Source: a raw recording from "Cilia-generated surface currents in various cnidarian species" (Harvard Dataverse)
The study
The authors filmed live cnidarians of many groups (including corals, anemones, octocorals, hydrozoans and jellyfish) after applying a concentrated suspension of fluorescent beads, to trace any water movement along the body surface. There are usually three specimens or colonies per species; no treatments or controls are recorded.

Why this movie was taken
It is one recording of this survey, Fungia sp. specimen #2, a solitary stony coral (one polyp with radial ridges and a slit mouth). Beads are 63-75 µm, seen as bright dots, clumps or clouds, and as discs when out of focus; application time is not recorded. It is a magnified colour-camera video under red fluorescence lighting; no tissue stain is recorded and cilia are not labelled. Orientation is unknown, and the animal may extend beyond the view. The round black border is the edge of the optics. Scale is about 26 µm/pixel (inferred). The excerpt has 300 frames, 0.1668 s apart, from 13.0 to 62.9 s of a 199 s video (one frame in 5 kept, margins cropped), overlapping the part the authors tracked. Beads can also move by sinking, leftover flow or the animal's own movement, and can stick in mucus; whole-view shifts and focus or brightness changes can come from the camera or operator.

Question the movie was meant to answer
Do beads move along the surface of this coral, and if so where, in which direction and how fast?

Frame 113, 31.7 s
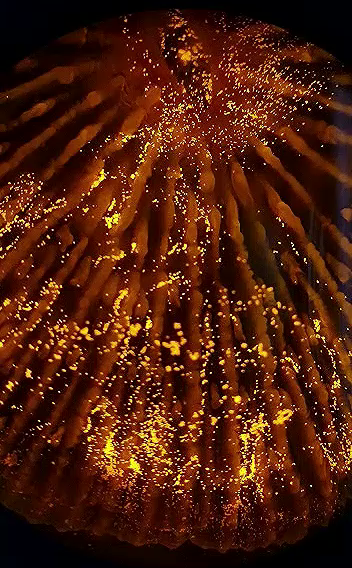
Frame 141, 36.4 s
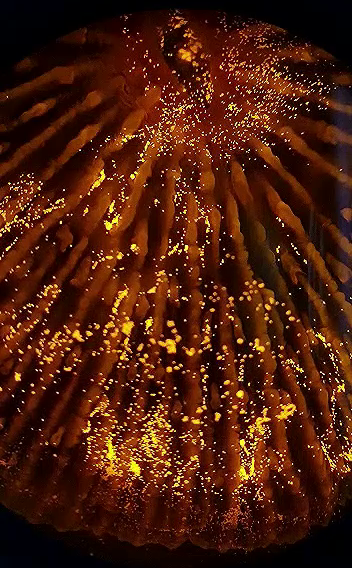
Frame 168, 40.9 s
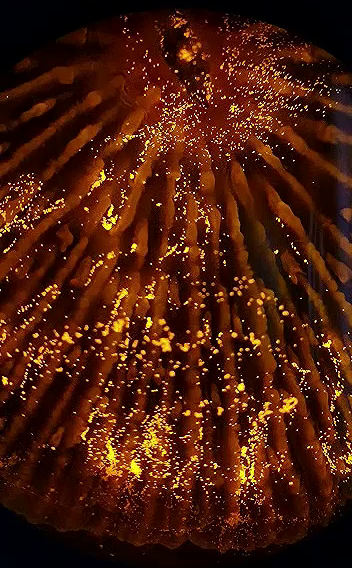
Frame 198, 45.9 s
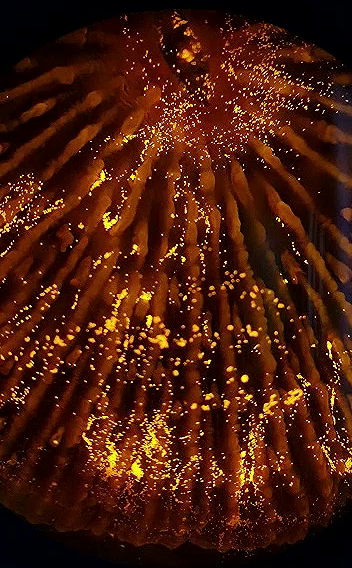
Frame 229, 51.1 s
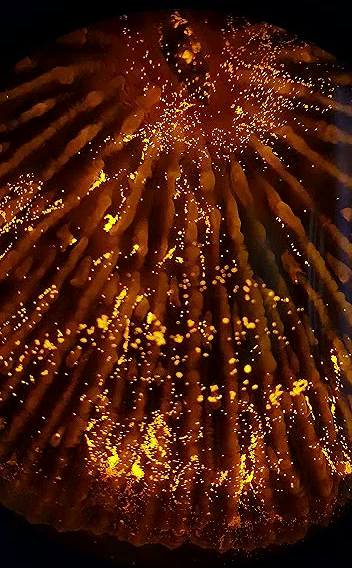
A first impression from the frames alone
Overlying stream speeds up about threefold while groove speed barely changes. The notes' measurements give the upper drift as about 0.02-0.03 mm/s near 30-36 s and 0.06-0.09 mm/s at 60-63 s, while loose groove beads rise only from about 0.16 to 0.18-0.19 mm/s. Leftover swirl from bead application should decay, so something is supplying momentum. A passive return flow driven only by groove cilia would not be expected to triple while the groove flow stays nearly constant. Unseen ciliary areas becoming active, thermal convection from the lamp, or air moving the water surface are possible; the frames do not choose.

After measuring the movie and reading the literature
Drifting beads above coral speed up in surges
Bead clumps drifting above a mushroom coral about doubled their speed over half a minute while beads streaming along its grooves changed little, but the clumps also surged sideways together, so outside water or air motion is a likelier, though untested, cause than the coral.

The cause is untested: there is no dish without coral, no covered dish, and only 50 s of a 199 s recording.

What is seen. Small sharp beads run outward along the coral's grooves, while soft, out-of-focus clumps glide over ridges and grooves alike. All 7 of 7 hand-tracked clumps are faster at 60-63 s than at 30-36 s, with a median ratio of 2.1, and 59-76 automatically tracked beads per window agree. The first reader's threefold holds only from the slow spell near 20 s. Speed rises at fixed places too, so clumps are not merely entering faster water. Outward groove beads rise about 20% at most, from 107 to 131 um/s, in a shrinking sample. The camera is still.

The stills hid a surge. Between 42 and 45 s, 7 of 7 clumps and 62 of 82 floaters gain more than 20 um/s to the right (3 go the other way), and by 52 s 55 of 71 swing back. This is one clear reversing surge in one movie. Slow sharp beads in the same area show a median change of 0 (6 of 61 with, 10 against), and the test would have found a shared surge.

What went against me. Followed through the whole clip, slow groove-level beads do track the floaters, at about 8% of the amplitude (r=0.55), and some margin beads lean the same way (14 of 50 against 3). For the fast groove stream itself the test is inconclusive (10 of 26 with, 11 against). I therefore do not claim that the grooves are immune, only that slow groove-level beads respond much less.

Inference. A broad drift that surges as a sheet, strongest far from tissue, suggests a push from outside the visible coral: air, lamp heat or slow dish motion. I give 75% for the surge and 55% for the rise, most of which is sideways. That the beads float at the water surface is not shown; they merely keep a roughly constant blur.

The first reader argued that a passive return flow could not rise under constant cilia. It could: in 1-2 cm of water momentum takes about 39-154 s to reach the top. I give this 20% for the rise; it cannot make the surge.

The doubling repeats in 0 of 2 other movies: specimen 3 rises only from 32 to 40 um/s and specimen 1 is untestable. The nearest paper opened is the source, PMC13111671, whose passages read report currents along ridges without separating this layer. What remains is a caution for this recording: drifting overhead beads should be told apart from beads on the coral.

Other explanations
A. Slow spin-up of a passive return flow over steadily beating groove cilia: about 20% as main driver of the rise. For: inward drift rises smoothly (clump mean 0.74 um/s per s), groove flow is outward, and textbook viscous spin-up for 1-2 cm of water is about 39-154 s, so constant cilia could give a rising overlying flow; the first reader's argument against this does not hold. Against: 1 of 6 clumps moves outward, most of the rise is sideways, an exponential fit gave no usable time constant, and it cannot give a surge reversing in about 8 s.
B. Unseen cilia switching on, or the coral changing its beat: about 10%. Not excluded outside the view; groove-stream surge response is inconclusive, so this is less firmly ruled out than the first draft said.
C. Residual swirl from application: about 8%. Decay alone cannot raise speed, but two decaying flows in opposing directions could uncover a third drift; it may explain the early rightward motion.
D. Clumps entering a faster part of a steady stream: about 4%. Fixed-point fits rise, but the affine model is coarse.
E. Camera shift, splice or tracking error: <3%. Tissue is still; hand-seeded and automatic tracks agree.
Air, lamp and sloshing cannot be separated here.

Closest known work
Nearest opened: PMC13111671, the source (opened). Same: animal, beads, outward ridge currents. Differs: pooled tracks, no split by height or time in the passages read.
PMC7200650 (opened, passages): Porites lutea, ciliary vortices near tissue below laminar overlying flow, with cilia-arrest control. Same: near-tissue and overlying flow treated apart. Differs: overlying flow is set by the flow chamber, no spontaneous speed-up.
PMC13319206 (abstract only, not opened): black coral ciliary flow.
Left as new: only the description of an unsteady, jointly surging overlying bead layer in this one recording; no match in my searches, which cover open papers only.

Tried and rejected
Colour-only floater fit: contaminated by static tissue. First event script failed on edge tracks, fixed in a check. Drop after 61 s in the a check plot is a smoothing edge effect; raw tracks give 71 um/s at 61.3-62.9 s. Exponential spin-up fit unusable. My first draft said groove beads do not share the surges; withdrawn after a check (slow white beads share about 8%, fast ones inconclusive).
Could processing make the result? Keeping one frame in 5 does not: motion is under 1 px per kept frame. The excerpt can: the rise starts near a slow spell and ends at the cut, so lasting acceleration cannot be judged, and a longer oscillation could look like a rise. Averaging over windows hides the surge but does not create it (seen in 7 of 7 single clumps). Distance and speed use an inferred 26 um/pixel at the tissue plane; ratios do not depend on it.

